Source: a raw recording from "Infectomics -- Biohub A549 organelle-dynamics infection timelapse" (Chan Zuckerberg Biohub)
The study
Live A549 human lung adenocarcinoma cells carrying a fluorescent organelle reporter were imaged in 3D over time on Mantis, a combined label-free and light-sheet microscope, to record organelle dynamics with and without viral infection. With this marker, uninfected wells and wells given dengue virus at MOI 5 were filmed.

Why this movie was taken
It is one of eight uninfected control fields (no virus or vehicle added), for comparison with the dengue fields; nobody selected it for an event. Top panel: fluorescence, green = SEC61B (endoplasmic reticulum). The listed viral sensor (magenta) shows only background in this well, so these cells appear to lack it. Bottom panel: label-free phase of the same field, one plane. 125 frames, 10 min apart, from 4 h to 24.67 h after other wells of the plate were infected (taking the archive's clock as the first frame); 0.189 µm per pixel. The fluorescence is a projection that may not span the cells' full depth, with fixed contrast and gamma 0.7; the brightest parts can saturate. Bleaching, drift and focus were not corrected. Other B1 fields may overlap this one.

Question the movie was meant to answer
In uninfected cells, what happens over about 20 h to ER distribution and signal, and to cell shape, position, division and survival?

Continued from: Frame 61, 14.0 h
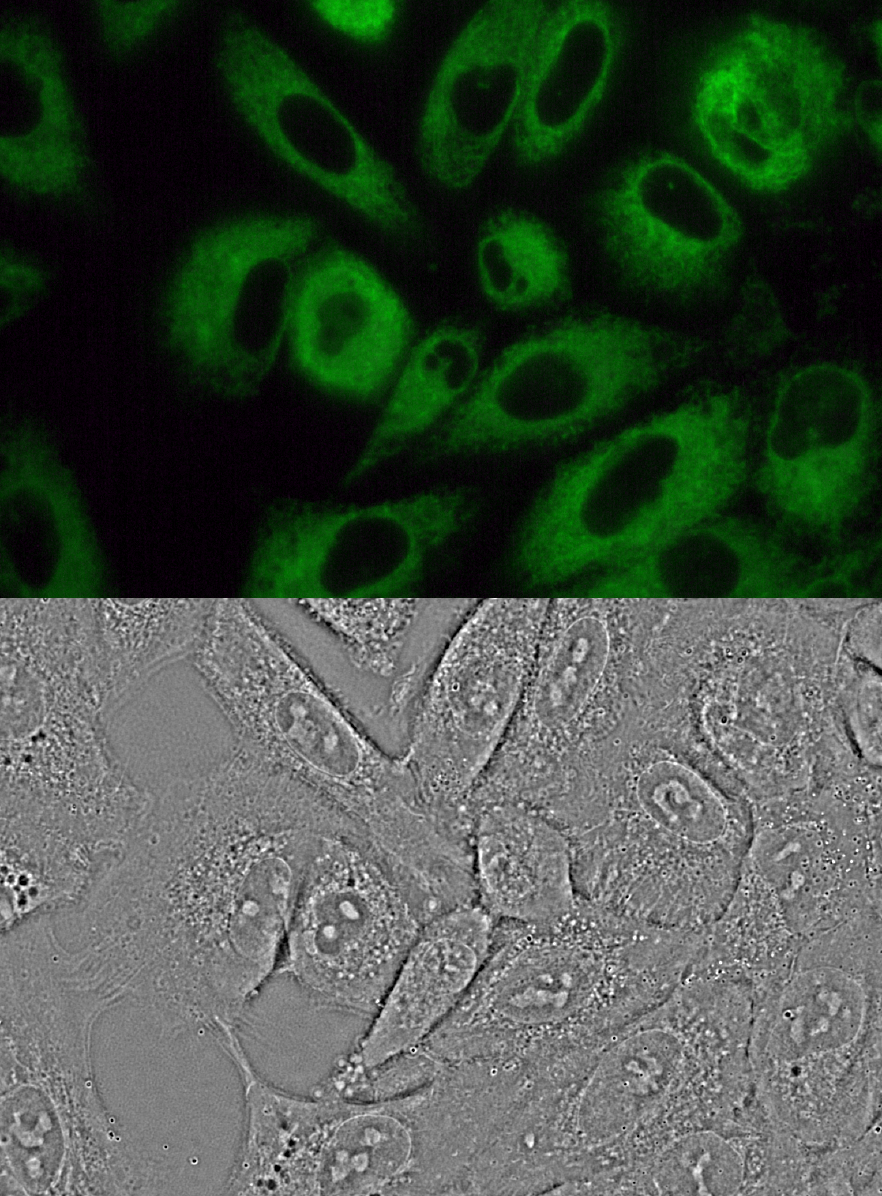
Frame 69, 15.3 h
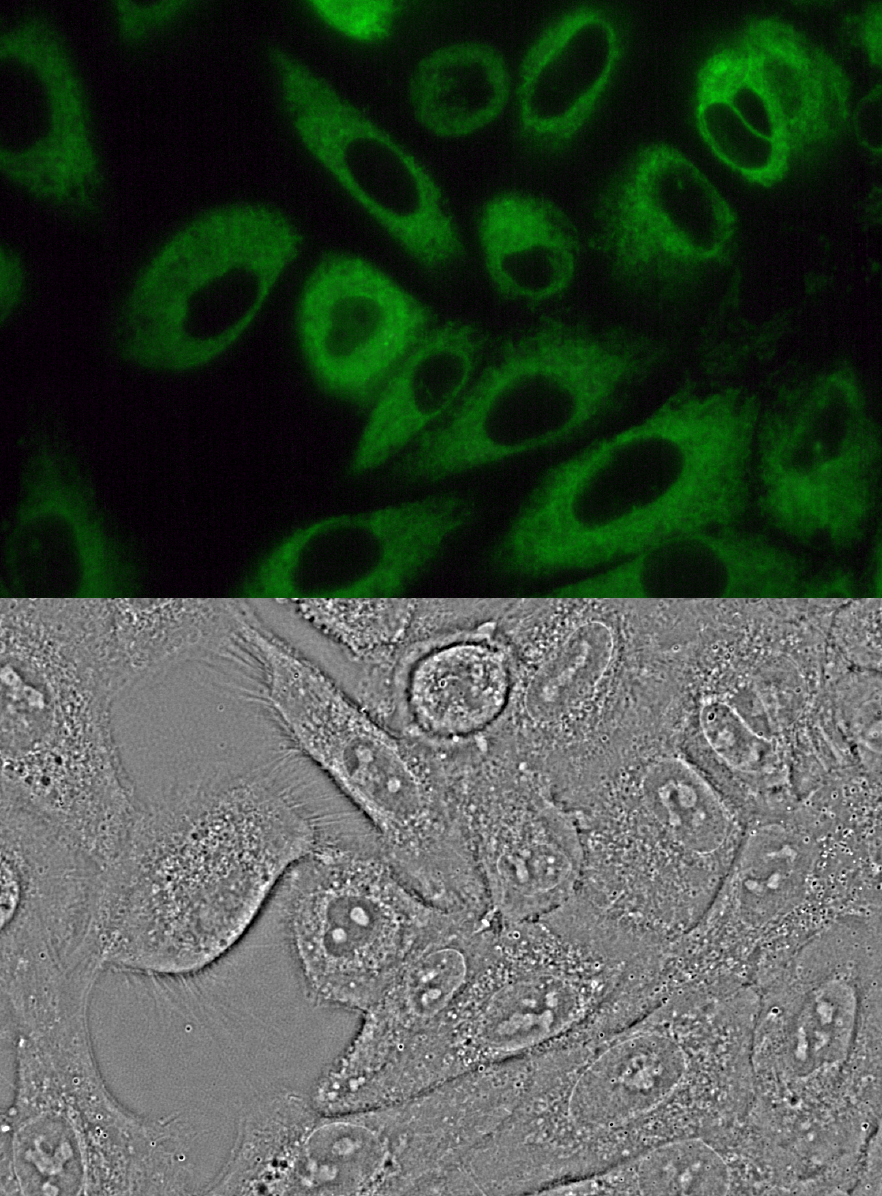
Another cell enters mitosis, at the top of the island opposite the spindle-shaped cell. It narrows by 14.5 h with its notched SEC61B rim intact, then rounds up at 14.7–14.8 h as the rim gives way to an irregular ER-poor core. By 15.3 h its ER forms a ring around that core, probably excluded by the spindle and chromosomes. No furrow is visible yet.

The central cell's daughters re-enter interphase: they spread, most SEC61B strands clear from their nuclei, and nucleoli reappear, as expected when envelopes smooth and transcription resumes.

The gap-facing pair separates again from 14.5 h, after the thin bridge across the lower bare patch is lost, so the closure at 14.0 h was temporary. The upper cell's nucleus shifts about 7 µm away; by 15.3 h its ER is compact and its thick rear trails retraction fibres. The spindle-shaped cell likewise moves about 15 µm inward, leaving fibres behind. Contraction is probably outpacing adhesion. No visible cell dies.

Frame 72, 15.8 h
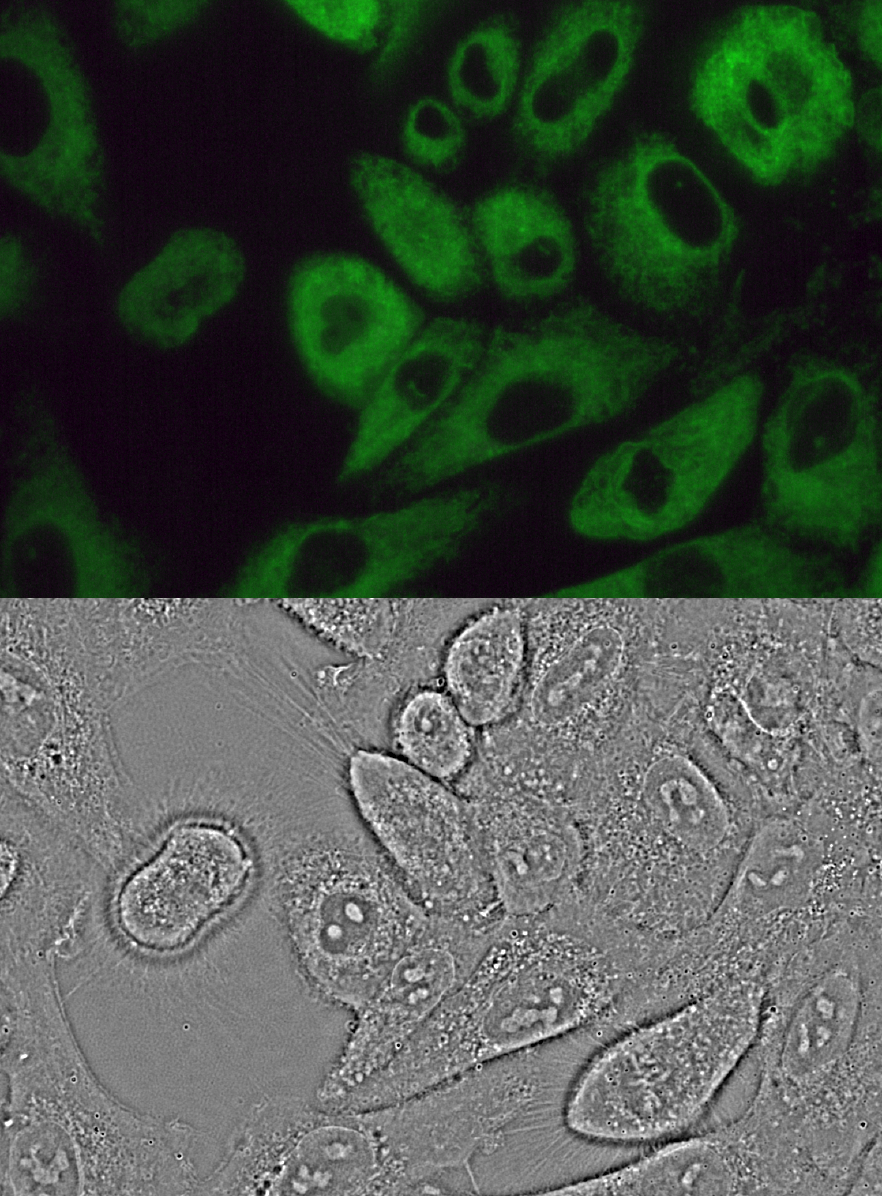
Mitosis is now spreading through the island. The top cell divides by 15.5 h amid blebbing, as expected from unsettled cortical tension. By 15.8 h its two daughters, unequal in outline, each have an ER ring around a clear core, consistent with nuclear envelope reassembly.

The upper gap-facing cell also enters mitosis. ER invades its nuclear area by 15.5 h, it rounds up by 15.7 h on radiating retraction fibres, and a waist at 15.8 h suggests furrowing has begun. Its compaction at 15.3 h was therefore probably early mitotic rounding, not just failed cohesion.

In the lower island, a large cell's smooth nuclear rim folds inward at 15.5 h and gives way to ER strands by 15.7 h. By 15.8 h the cell has narrowed around an irregular ER-poor core, a sequence that fits envelope breakdown and chromosome gathering.

The spindle-shaped cell draws in its rear and thickens, losing its distinct nucleus at 15.8 h; mitotic entry is possible, but thickening or focus could also hide the nucleus. No visible cell dies.

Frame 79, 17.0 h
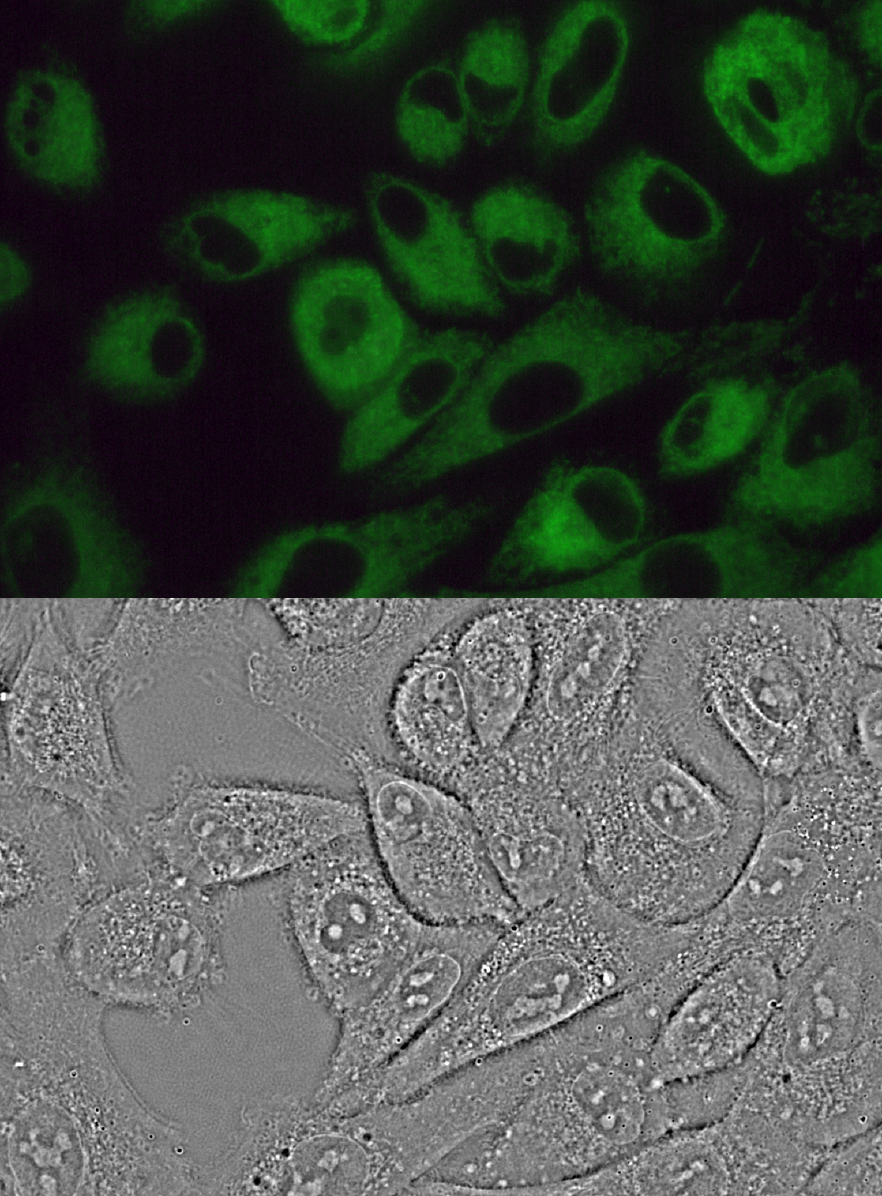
The island completes two more divisions, and their daughters return quickly toward interphase. The upper gap-facing cell has split by 16.0 h; its daughters crawl apart by 16.3 h, still joined by a phase-bright bridge, probably the midbody. The large lower-island cell rounds up and divides by 16.3 h. By 17.0 h all four daughters have spread, and SEC61B encloses a clear nucleus in each, with nucleoli emerging, as expected once envelopes reseal. In both pairs the nuclei lie toward the sister, with ER massed on the far side. The top pair also broadens and regains nucleoli.

The spindle-shaped cell shows an oval SEC61B-rimmed nucleus at its gap-facing end by 16.3 h, later with nucleoli, so my suggestion of mitotic entry was wrong.

Across the gap, an edge cell narrows by 16.3 h, is rounded at 16.7 h and re-spreads with lobed ER-free areas by 17.0 h. This is probably another mitosis, but any sister lies outside the field. No visible cell dies.

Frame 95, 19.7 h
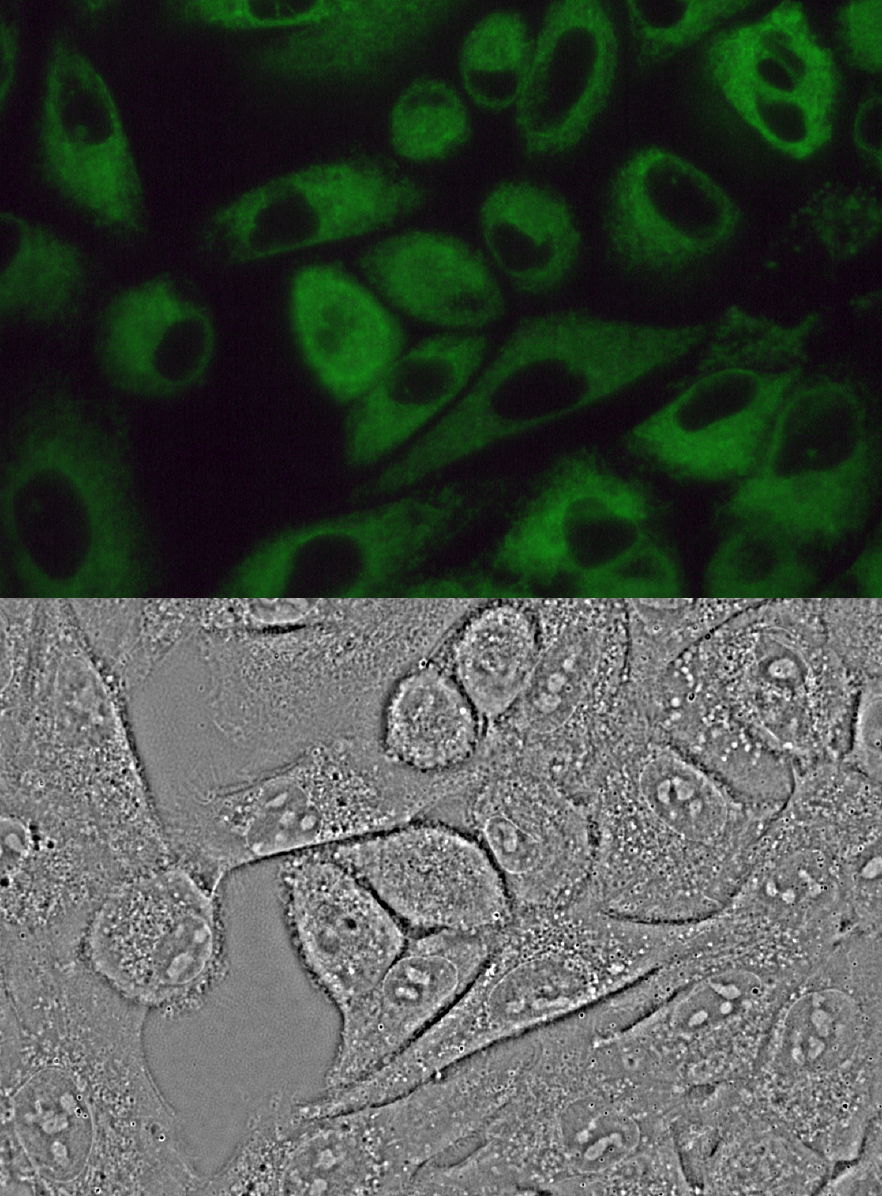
The island is now sorting into spread and contracted cells. The spindle-shaped cell draws in its gap-facing tip from 17.5 h and is a compact lens by 18.2 h, with ER over its nuclear area. It stays angular without a furrow to 19.7 h, and the lower partner also compacts while its nuclear outline blurs. Contraction and thickening probably hide both nuclei, though early mitosis cannot be excluded. The top sisters also remain rounded, one without a distinct nucleus; so soon after division, poor spreading is likelier than another mitosis.

In contrast, the large lower-island cell's daughters flatten and broaden their ER. Another cell at the lower edge loses its SEC61B-outlined nucleus by 17.5 h and is round by 17.7 h; a furrow shows at 18.0 h and two bodies by 18.2 h, which flatten from 18.8 h. This is a complete division in under an hour from loss of the nuclear outline.

Beside the gap, one daughter of the upper cell moves its nucleus about 10 µm from its sister. A straight, dark margin now separates the two bare patches, consistent with a membrane edge under tension. No visible cell dies.

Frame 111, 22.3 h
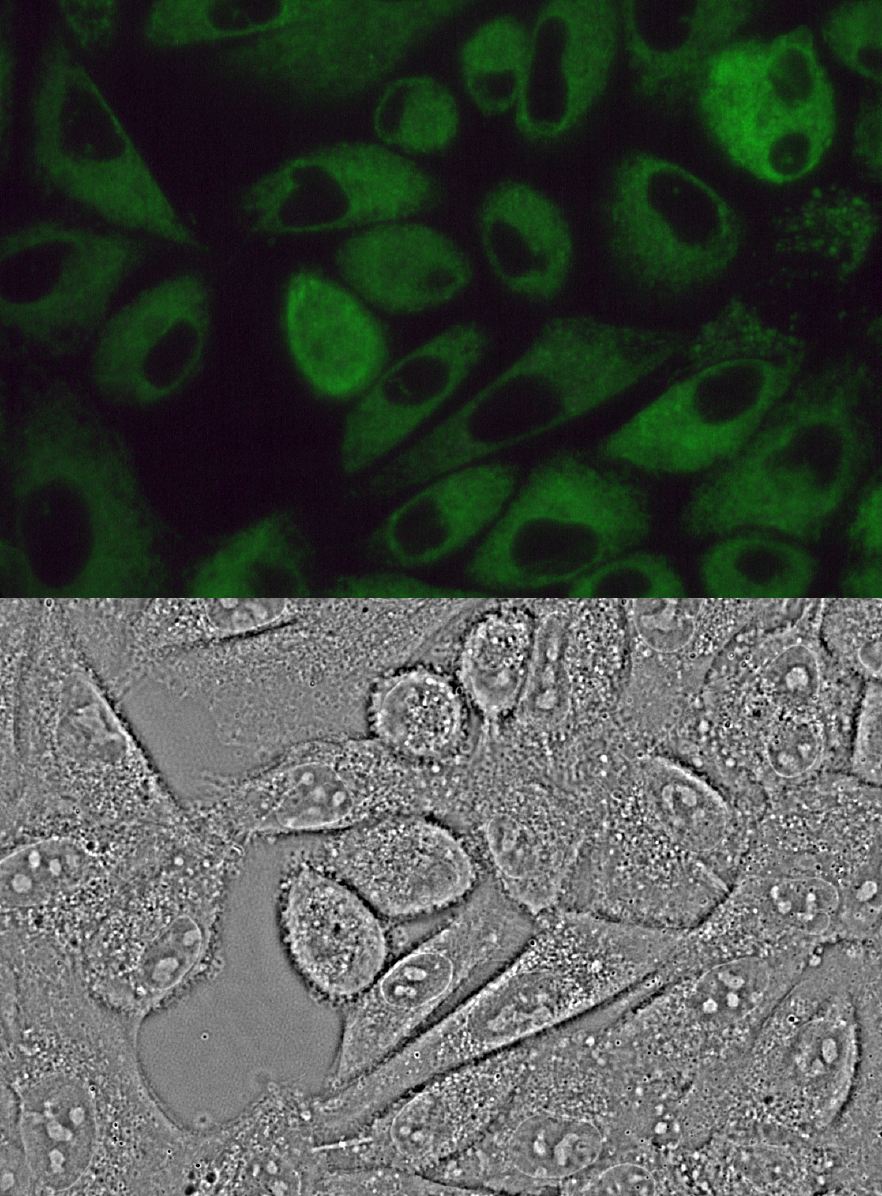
Another mitosis proceeds normally at the lower edge of the gap, in the granule-bearing cell that had earlier ruffled there. Its SEC61B rim is intact at 19.8 h; by 20.2 h ER strands break up the nuclear area as it pulls in its long processes, and by 20.5 h it is a thick, sharp-edged lens around an irregular ER-poor core. Two rounded daughters are present by 20.7 h, about 30 minutes after the envelope opened. By 21.0 h SEC61B encloses new nuclei, and by 22.3 h the daughters have re-spread with nucleoli and a phase-bright strand between them, probably a midbody bridge or retraction fibre.

Of the two compacted cells beside the gap, the dimmer shows a SEC61B-rimmed nucleus at 21.0–21.5 h, arguing against mitosis; overlying ER or focus hides it at other times. Its brighter neighbour rounds further without a furrow. More than 2.5 h in this state far exceeds the divisions seen here, so persistent contraction is likelier, though mitotic arrest is not excluded. One top sister regains a clear nucleus, supporting slow re-spreading.

Across the gap, a rounded cell flattens from about 21 h, and the tense margin between the bare patches softens by 22.3 h. No visible cell dies.

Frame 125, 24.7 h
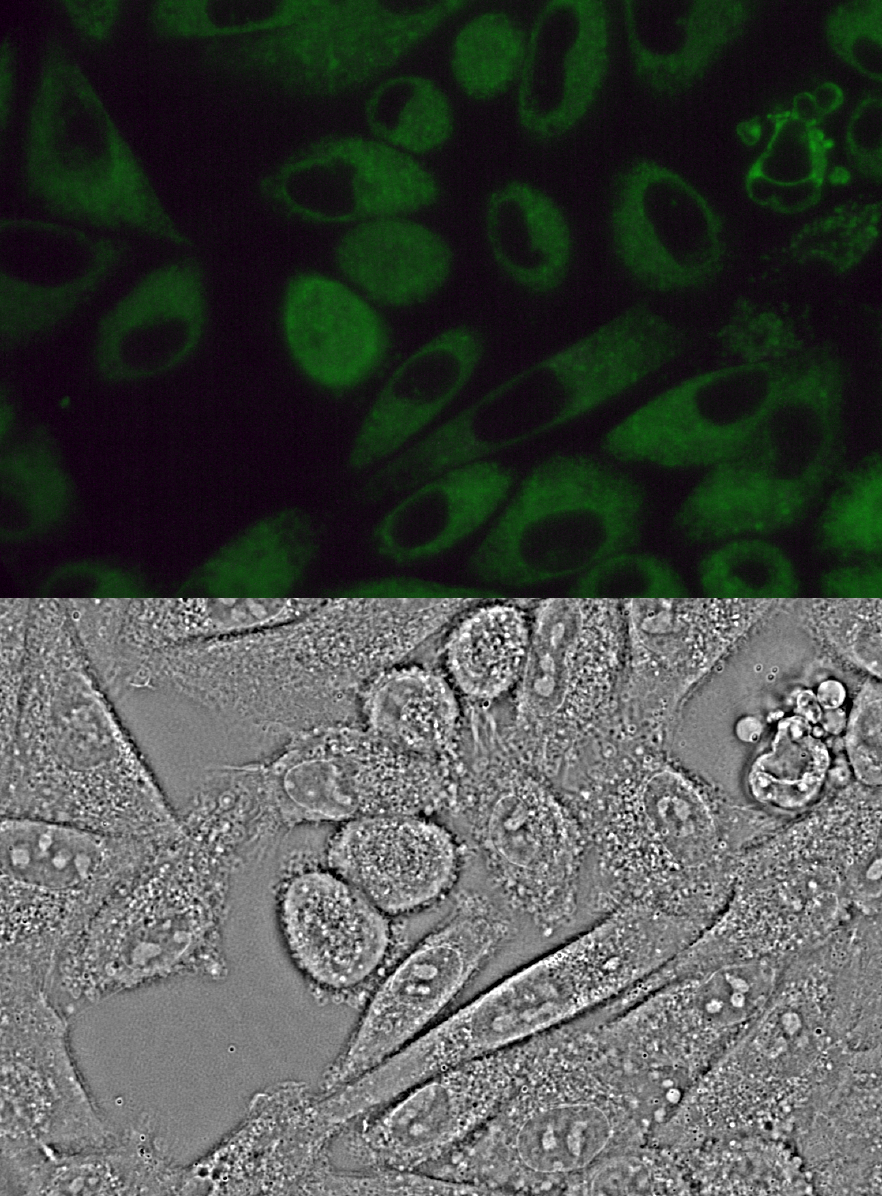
One cell divides and another dies within the same hour. Beside the gap, the large flat cell enters mitosis: its nucleus is intact at 23.5 h, ER strands invade the nuclear area by 23.7 h, and at 23.8–24.0 h it rounds up on retraction fibres around an irregular ER-free core, as expected after envelope breakdown. By 24.2 h its single ER body has become two blebbing daughters, and by 24.5 h both re-spread with ER around new nuclei. The bare patch widens mainly because the rounding mother gave up her footprint.

The first visible death strikes an apparently binucleate, SEC61B-rich cell in the upper island. At 23.8 h it is still spread, with ER around two nuclei containing nucleoli. Ten minutes later, at 24.0 h, it has shrunk into a refractile, blebbing body, leaving bare substrate, and to 24.7 h SEC61B traces collapsed membrane around hollow compartments. The blebbing collapse resembles apoptosis, perhaps progressing to secondary necrosis, but no death marker confirms this. Without virus, it counts as background death; stress or light exposure could contribute.

The two compacted cells stay rounded without furrows, favouring persistent contraction, though arrest remains possible. One top sister rounds further and ER hides its nucleus again, so my "slow re-spreading" was premature.

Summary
These A549 cells keep their ER, the membrane where new secretory and membrane proteins are made, as dense perinuclear stores joined to thinner peripheral networks, and reshape it as they move and divide. From 4 to about 12.5 h, cells around the gap extend and withdraw ruffles over 10–30 minutes. ER usually stops short of these fronts, as expected if actin leads, but moves forward when a protrusion becomes spread cytoplasm (8.7–9.5 h), then withdraws by 10.3 h. Nuclei dent, fold and recover.

No division is seen for the first 8.5 h. Seven cells then divide in view (central, 13.0–13.7; top, 14.5–15.5; upper gap-facing, 15.5–16.0; large lower-island, 15.5–16.3; lower edge, 17.5–18.2; granule-bearing, 20.2–20.7; large flat gap cell, 23.7–24.2), and two more are probable at the field's edges (12.5–13.0 and 16.3–17.0 h). ER leaves the mitotic core, passes to both daughters and encloses new nuclei within an hour or so. Later, several cells stay rounded, cohesion around the gap falters, and one cell dies between 23.8 and 24.0 h.

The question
This movie answers the question partly. Cell behaviour is clear: uninfected cells retain perinuclear ER, change shape reversibly, divide and mostly survive. Most shift by roughly 10 µm and turn back, but the spindle-shaped cell advances in bouts and ends nearly 40 µm away by 15.7 h. Key frames are 4.0, 6.3 and 8.7 h for motility, 13.0–16.3 and 23.5–24.2 h for mitosis and 23.8–24.0 h for death.

The SEC61B signal in cell areas falls field-wide by about three quarters between 4.0 and 24.7 h, with about half lost by 8 h. Control fields from this well and another fall by about 65–80% as well, so the loss is not peculiar to these cells. Bleaching probably contributes, but reporter loss, dilution by division and focus drift cannot be separated, so the fall is not evidence that ER was lost. Fine tubules cannot be followed reliably through defocus, such as at 7.8 h. One field gives no reliable division or death rates, and comparison with dengue needs the infected fields.

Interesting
1. Divisions are absent until about 12.5 h, then recur to 24.2 h, with four between 13 and 16.3 h. The cells could be partly synchronised by plating or a medium change, or be recovering from a delay. The late start is clear, but synchrony is uncertain with so few cells. Counting mitoses across all control fields, with a FUCCI cell-cycle reporter, would test it.

2. A SEC61B-lined nuclear cleft lasts from about 4.5 h to 9.5 h, then disappears by 9.8 h without mitosis; the same cell divides normally at 15.5–16.3 h, so the fold did not bar division. Envelope folds may store surface that unfolds under cell tension. The smoothing is well supported, its mechanical cause only a guess. Lamin imaging while actomyosin is inhibited or cells are stretched would test it.

3. Two cells beside the gap round up and stay so for hours to 24.7 h without furrowing, while an apparently binucleate cell elsewhere dies. In another field of this well, a large cell that appears to hold two nuclei after an abnormal three-way division also collapses near the end. Persistent contraction, mitotic arrest or cumulative light stress could explain the rounding, and a link to the deaths is speculative. DNA, phospho-histone H3 and caspase markers, plus fields given less light, would separate these.

